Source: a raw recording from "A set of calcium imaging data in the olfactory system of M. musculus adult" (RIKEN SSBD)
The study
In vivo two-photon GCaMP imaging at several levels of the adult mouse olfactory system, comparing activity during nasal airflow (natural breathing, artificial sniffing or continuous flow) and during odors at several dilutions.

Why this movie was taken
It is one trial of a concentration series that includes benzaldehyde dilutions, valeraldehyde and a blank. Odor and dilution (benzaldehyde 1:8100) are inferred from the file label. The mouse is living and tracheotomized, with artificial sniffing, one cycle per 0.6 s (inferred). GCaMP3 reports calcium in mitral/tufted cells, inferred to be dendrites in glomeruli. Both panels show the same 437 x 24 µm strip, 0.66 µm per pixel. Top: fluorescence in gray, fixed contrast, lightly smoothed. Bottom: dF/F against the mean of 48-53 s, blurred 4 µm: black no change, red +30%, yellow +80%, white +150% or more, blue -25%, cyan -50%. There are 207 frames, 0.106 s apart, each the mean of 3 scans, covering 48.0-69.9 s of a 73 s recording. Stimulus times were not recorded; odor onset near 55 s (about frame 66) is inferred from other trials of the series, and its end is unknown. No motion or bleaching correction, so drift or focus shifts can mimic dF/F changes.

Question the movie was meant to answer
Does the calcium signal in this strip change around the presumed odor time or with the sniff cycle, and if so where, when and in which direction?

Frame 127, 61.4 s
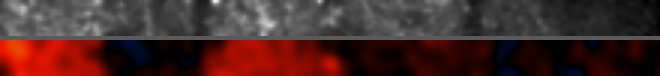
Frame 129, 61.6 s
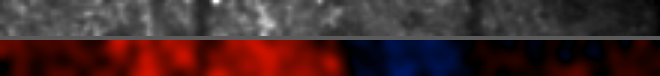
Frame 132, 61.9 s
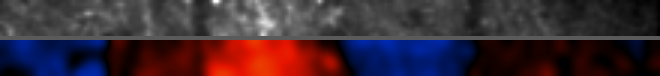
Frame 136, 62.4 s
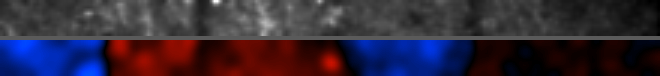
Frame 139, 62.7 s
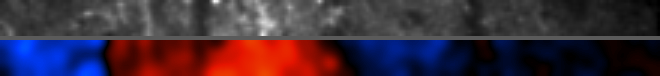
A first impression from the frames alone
A glomerulus slightly suppressed by odor becomes enhanced for about 5 s when its neighbors' response collapses. Seen: this block dips 10-15% below its mean just after presumed onset and recovers in sniff-timed steps. At 61.4 s it jumps to about 19%, reaches peaks of 37-38% at 63.3-63.9 s, and fades by about 67.5 s. It keeps pulsing with each sniff, and the processes brighten in place. From the notes: its 61.5-64 s mean is about 1% in the blank, 25% here, 36% at 1:2700 and 49% at 1:300. A slow build-up over several sniffs and a 5 s life do not look like a single passive rebound. Inference: release from inhibition by the responders, increased presynaptic gain of sensory terminals, or a true off response of this receptor, for example to odor leaving the mucosa. Known: off responses occur in juxtaglomerular neurons, so a mitral/tufted sign change that scales with concentration deserves testing.

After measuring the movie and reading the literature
A glomerulus dimmed by odor brightens afterwards
In one mouse, a cluster of smell-relay nerve endings dimmed slightly when benzaldehyde arrived and became brighter than at rest for many seconds around and after its presumed end, in three of three benzaldehyde recordings; a 2026 study already describes this kind of after-response, and its cause was not tested here.

No test in these movies can establish the mechanism: there is no drug, no sensory-terminal imaging, no varied odor duration, no stimulus trace and no repeat of any condition. What follows is one putative glomerulus in one mouse, five trials.

Seen: in 3 of 3 benzaldehyde trials the middle block dims at onset and then becomes brighter than at rest. At 1:8100 it falls to -12% (56.3 s), returns to about zero by 60 s, rises steeply near 61.5 s, peaks at a sniff-averaged +28% (63.3 s) and is +6% at 69 s. Single frames reach 37-39%. The 61.6-64.1 s means are 48.9, 35.9 and 23.6% for 1:300, 1:2700 and 1:8100, 5.8% for valeraldehyde and 0.6% for the blank; other block limits and the gray panel give the same order.

Could processing produce it? Three-scan averaging, blur and the color scale cannot create a change that is present in gray, uniform over four quarters, absent in the blank and opposite to the neighbors; lateral shift is at most 0.03 um. The excerpt ends at 69.9 s, so decay at higher doses is cut off, and a small axial shift lacks an independent channel.

The reader's link to neighbor collapse is only partly right. At 1:300 the end glomerulus is below 10% by 58.5 s, but the steepest rise of the middle block is at 61.26 s; all four odor trials rise steeply at 61.16-61.58 s and the blank does not. This is probably odor-off (inferred). A slower climb begins earlier, and its order follows decline of the end glomerulus, so a contribution is possible.

Measurements against my reading: the climb at 1:300 happens while the right responder is still about +65%; valeraldehyde also climbs and steps; suppression is weakly dose-ordered (-12.4, -11.6, -9.9%); lasting right-glomerulus activity after valeraldehyde may hide a rebound; file order runs with dose; and the blank is imperfect, with a weak end-glomerulus response, a +23% middle transient at onset and a +11% second-block step at 61.2 s. My best guess, lifting of inhibition over a slowly built drive, stands at about 50%; a receptor origin at about 25%.

The source text was not available. PMC13066794, which I opened, already reports inverted OFF responses and rebound excitation in mouse mitral/tufted glomeruli and proposes release of inhibition; it leaves concentration scaling untested. Only the dose ordering might be new, and it rests on three unrepeated trials.

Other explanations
(a) Receptor or sensory-neuron origin, about 25%: odor suppresses airflow-driven or spontaneous input, with rebound on removal. Needs terminal imaging; cannot be run. Against: the rise starts during presumed odor at 1:300; PMC13066794 argues sensory inhibition is unlikely to be the sole cause.

(b) Intrinsic post-inhibitory rebound, about 10%. For: suppression is weakly ordered with benzaldehyde dose (-12.4, -11.6, -9.9%; SE 0.6-1.2, so not separable). Against: valeraldehyde suppresses most (-20.1%) and ends at only +5.8%. But valeraldehyde leaves the right glomerulus at +36% after offset, so continuing inhibition could hide a rebound; one trial cannot settle this.

(c) Lingering or low-concentration odor exciting this glomerulus, about 10%. For: the right glomerulus stays active to about 65.5 s after valeraldehyde. Against: the weakest dose suppresses at onset and gives the smallest enhancement.

(d) Flow or valve change, about 3% as the whole cause. For: the second block steps +11% and the right block +5% in the blank at the same time. Against: middle block +0.2%.

(e) Motion, focus, bleaching, display, about 2%.

(f) Neighbor collapse as sole trigger: rejected by timing for the end glomerulus at 1:300; a contribution is possible, since climb order follows its decline (58.5, 59.6, 61.6 s).

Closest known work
Nearest opened: PMC13066794, Moss et al. 2026 iScience. Same: two-photon imaging of mouse mitral/tufted dendrites by glomerulus; anticorrelated ON and OFF patterns; 'rebound excitation of glomeruli after suppression during odor presentations'; persistence of seconds or longer; release of odor-evoked inhibition proposed. Different: awake, GCaMP6f, fixed concentrations; it says concentration scaling 'remains to be tested'. Left as possibly new: dose ordering of the OFF size in one glomerulus under artificial sniffing, with no repeats.

PMC3578271 (opened): OFF juxtaglomerular neurons; rebound spiking in 4 of 7 inhibited ones; different cell class.
PMC11908152 (passages opened): mitral/tufted glomeruli shift between suppression and excitation with concentration; no post-odor result in the passages seen.
PMC8059884 (passages opened): slow facilitating and prolonged post-offset glutamate signals onto mitral/tufted cells.
PMC8127944 (passages opened): cites rebound after inhibition in tufted cells.
PMC3610170 (passages opened): offset responses can come from sniff bursts in awake mice.
PMC7335155 (passages opened): sensory-neuron antagonism.
PMC4219419, PMC12236928 (opened, no match for the offset or rebound terms searched); PMC5890244 (opened, only unrelated matches).
Not openable: Patterson 2013, Economo 2016, Inagaki 2020.

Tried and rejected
Motion, focus and bleaching; saturation and duplicates; bleed-through (neighbors move the other way); choice of block limits and color decoding (gray gives the same order); valve step as whole cause; neighbor collapse as sole trigger. End-glomerulus integral versus rebound is inverse within benzaldehyde (2.5, 3.4, 5.0 against 49, 36, 23%), contrary to a rebound that grows with that neighbor's total response; these integrals are lower bounds because the color scale caps at +150%. Right-glomerulus integral is ordered with rebound (3.7, 1.6, 1.1) but valeraldehyde breaks it (4.1 against 6%). Too few trials for a correlation. Movie _26 was not in the list. Withdrawn after recheck: that suppression is equal across doses, and that the step or climb is benzaldehyde-specific.

